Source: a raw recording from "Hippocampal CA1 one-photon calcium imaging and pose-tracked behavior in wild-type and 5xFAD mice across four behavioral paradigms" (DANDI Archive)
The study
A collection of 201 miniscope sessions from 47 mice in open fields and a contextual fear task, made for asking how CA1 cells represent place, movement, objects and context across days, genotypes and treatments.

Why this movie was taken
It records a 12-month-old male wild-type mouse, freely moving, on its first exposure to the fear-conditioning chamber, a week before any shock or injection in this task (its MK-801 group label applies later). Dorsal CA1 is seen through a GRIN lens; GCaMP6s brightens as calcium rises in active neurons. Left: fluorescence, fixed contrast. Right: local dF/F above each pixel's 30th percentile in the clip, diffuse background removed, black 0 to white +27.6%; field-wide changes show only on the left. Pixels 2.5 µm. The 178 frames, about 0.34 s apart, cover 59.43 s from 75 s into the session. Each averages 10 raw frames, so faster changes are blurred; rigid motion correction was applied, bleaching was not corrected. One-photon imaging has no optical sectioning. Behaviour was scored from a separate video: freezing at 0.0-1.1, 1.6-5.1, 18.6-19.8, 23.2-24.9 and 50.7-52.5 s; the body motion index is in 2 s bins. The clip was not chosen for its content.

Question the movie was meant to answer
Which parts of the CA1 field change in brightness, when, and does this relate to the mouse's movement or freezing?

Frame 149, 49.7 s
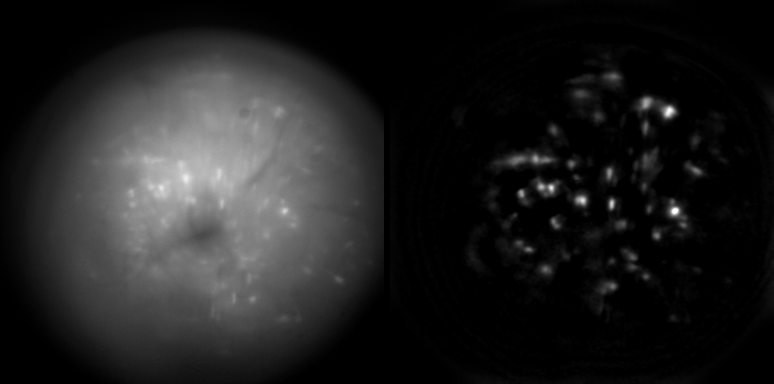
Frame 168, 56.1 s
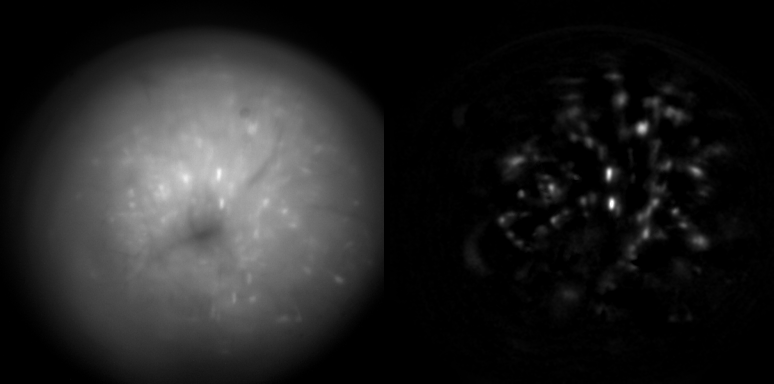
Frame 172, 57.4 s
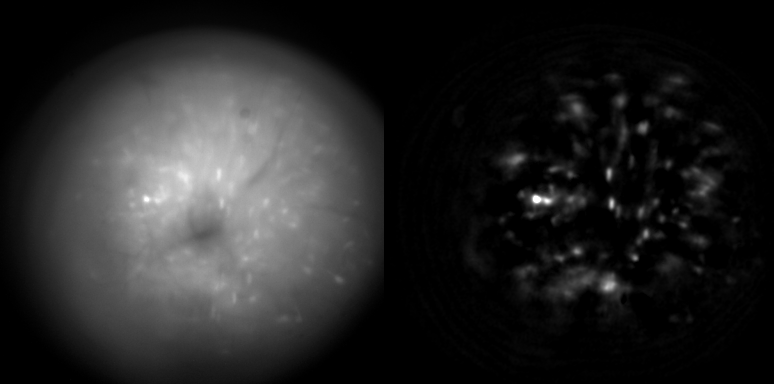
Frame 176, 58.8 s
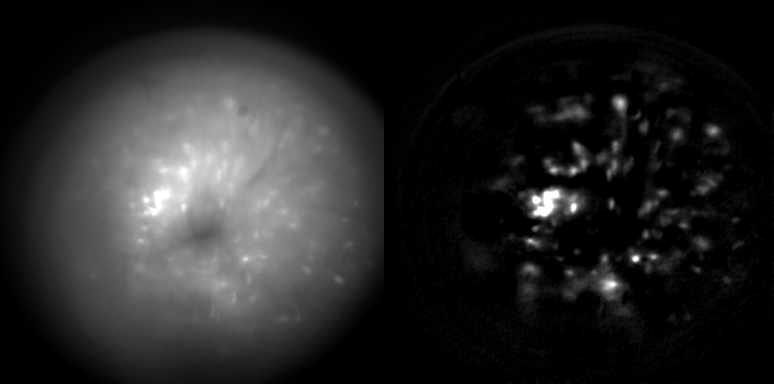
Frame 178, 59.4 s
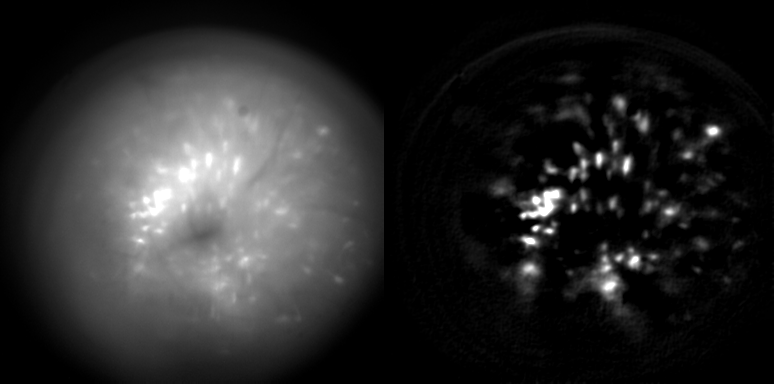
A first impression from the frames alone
Locally spreading CA1 activation: a possible slow calcium micro-wave, not an ordinary ensemble. Seen: the outer near-flank cell and its inner neighbour rise first (56.4-57.4 s). Cells toward the dark area follow, then cells below, then the gaps between them (57.8-58.8 s). By the end a contiguous patch clips even in the raw light. Earlier ensembles in this clip were scattered separate somata with silent cells between them; here almost every source in one neighbourhood is on. The same neighbourhood held a smaller set of bright cells at about 43-54 s, which faded before this. Established: slow, local, artefactual calcium micro-waves have been described in hippocampus after AAV expression of calcium indicators, and one-photon scatter can fuse somata. Inference: stepwise growth among contiguous neighbours fits a travelling local event (indicator-related, hyperexcitable or glial) at least as well as place coding. If so, it matters for how sessions in the dataset are filtered.

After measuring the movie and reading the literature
A patch of memory-region cells brightens together
In the last three seconds of the clip one patch of the hippocampus became brighter than at any earlier time; neighbouring cells tended to light together, but they did not light in order outward from the first cell, so a slow travelling wave is not supported and the cause is unknown.

The first reader saw a patch in the near flank of this CA1 field light up in the last three seconds and proposed a slow travelling calcium micro-wave. The patch is real: one event in one clip. The flank ends 51 grey levels above its level before the event, while the field edge gains 6. It is the strongest local event of the clip (27.3%, next 20.0%), and the contiguous bright area is twice any earlier one. Eleven sources within 75 um of its centre rise.

The description of its growth is only partly right. The outer flank cell comes first, but after that onset does not follow distance from it. None of 24 overlapping tests, using three source sets, two onset measures and four radii, is significant. Neither a plane nor a radial front fits better than shuffled onsets. The same order test recovers synthetic waves of 15 to 200 um/s in at least 90% of runs. Sources over 200 um away join early.

Some results go the other way. Neighbours do switch on at similar times (12 of 12 tests within 200 or 300 um at p of 0.02 or less, uncorrected). Scattered light can cause that, but so could spread from patch to patch. The stepwise growth of the connected area is no evidence either way, because shuffled onsets and a fast wave both produce it.

'Almost every source on' is not right: 11 to 14 of 27 flank sources are active, little above earlier maxima of 8 to 13. Clipping, at the display limit, may hide some.

Movement does not explain it. Whole-field brightness follows movement (r=0.55), but the patch appears in one of four bouts, and local flank brightness barely follows movement otherwise (r=0.15).

My reading, at about 55%, is a local CA1 burst without outward order, merged by one-photon scatter. Its cause is untested; a hyperexcitable or indicator-driven patch stays possible. The published micro-waves move at 5-25 um/s over dozens of seconds; this event matches in size and virus dose only.

Averaging ten raw frames blurs order below 0.34 s, so a faster sequence could be hidden. Background subtraction shapes the right panel, but the rise is in the fluorescence panel too. The excerpt ends at the peak, so duration and decay are unknown.

Multi-source patches were counted in three of five other movies, wild type and 5xFAD. The same mouse a month later shows nothing comparable at this site (11.4%). The record read mentions no such event, and no source paper was found.

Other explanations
1) Indicator-related calcium micro-wave (about 0.15). FOR: AAV GCaMP6s at about 1e13 vg/mL in CA1, 200-300 um scale, neighbours alike in onset. AGAINST: published 5-25 um/s over dozens of seconds; no outward order in 24 tests, and sources over 200 um away on within 1 s of the first cell. Not excluded: irregular or many-seed spread, or a wave faster than 200 um/s. 2) Stationary hyperexcitable or epileptiform patch (about 0.2). FOR: exceptional amplitude, neighbours alike, not tied to movement bouts; a stronger patch in a 5xFAD animal (61.8%). AGAINST: patches also occur in wild-type F32; one event, no decay or LFP. It overlaps the main reading and differs only in cause. 3) Two or three true sources with scatter (about 0.04). AGAINST: 11 resolved maxima within 75 um, though not demixed. 4) Glial wave (about 0.04). AGAINST: most new light is in soma-like spots. 5) Motion, focus or lamp artefact (about 0.02). AGAINST: sub-pixel shift; edge rise of 6 levels.

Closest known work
Nearest opened: PMC11265795 (passages plus a 12,000-character section), calcium micro-waves in CA1 after AAV-synapsin GCaMP, two-photon. Same: CA1, GCaMP6s, about 1e13 vg/mL, 200-300 um scale, neighbours recruited. Differs: synapsin not CAG promoter, 5-25 um/s over dozens of seconds, plateau-like; ours shows no outward order. Left as new: only one truncated example under CAG in a miniscope. PMC12517686 (opened, passages): voltage imaging in novel exploration, about 40% of CA1 pyramidal cells synchronous within about 25 ms. Same: synchronous CA1 recruitment in a novel place. Differs: voltage, head-fixed, soma pairs at least 70 um apart, no local patch described in passages read. PMC12933062 (opened, passages): freely moving two-photon, no anatomical clustering of place cells; notes that bleed-through may explain earlier reports of clusters, a caution that applies here. PMC4770289 (search opening only, not opened): kainate-evoked large calcium flashes in CA1; no drug here.

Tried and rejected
Movement as the cause: 1 of 4 bouts, r=0.15 without the last two bins; my first draft leaned on this and it is withdrawn. Jumps in connected radius as evidence against a wave: shuffled onsets and a 100 um/s wave both give them; withdrawn. Sliding-window density across movies (the script failed on F11, which had no window with 8 onsets). Radial fits on bursts elsewhere gave p=0.04 (F32) and 0.02 (F36 later session, n=7) among seven uncorrected tests; not taken as waves. Pixel area without seed connection was uninformative because global brightening crosses low thresholds.

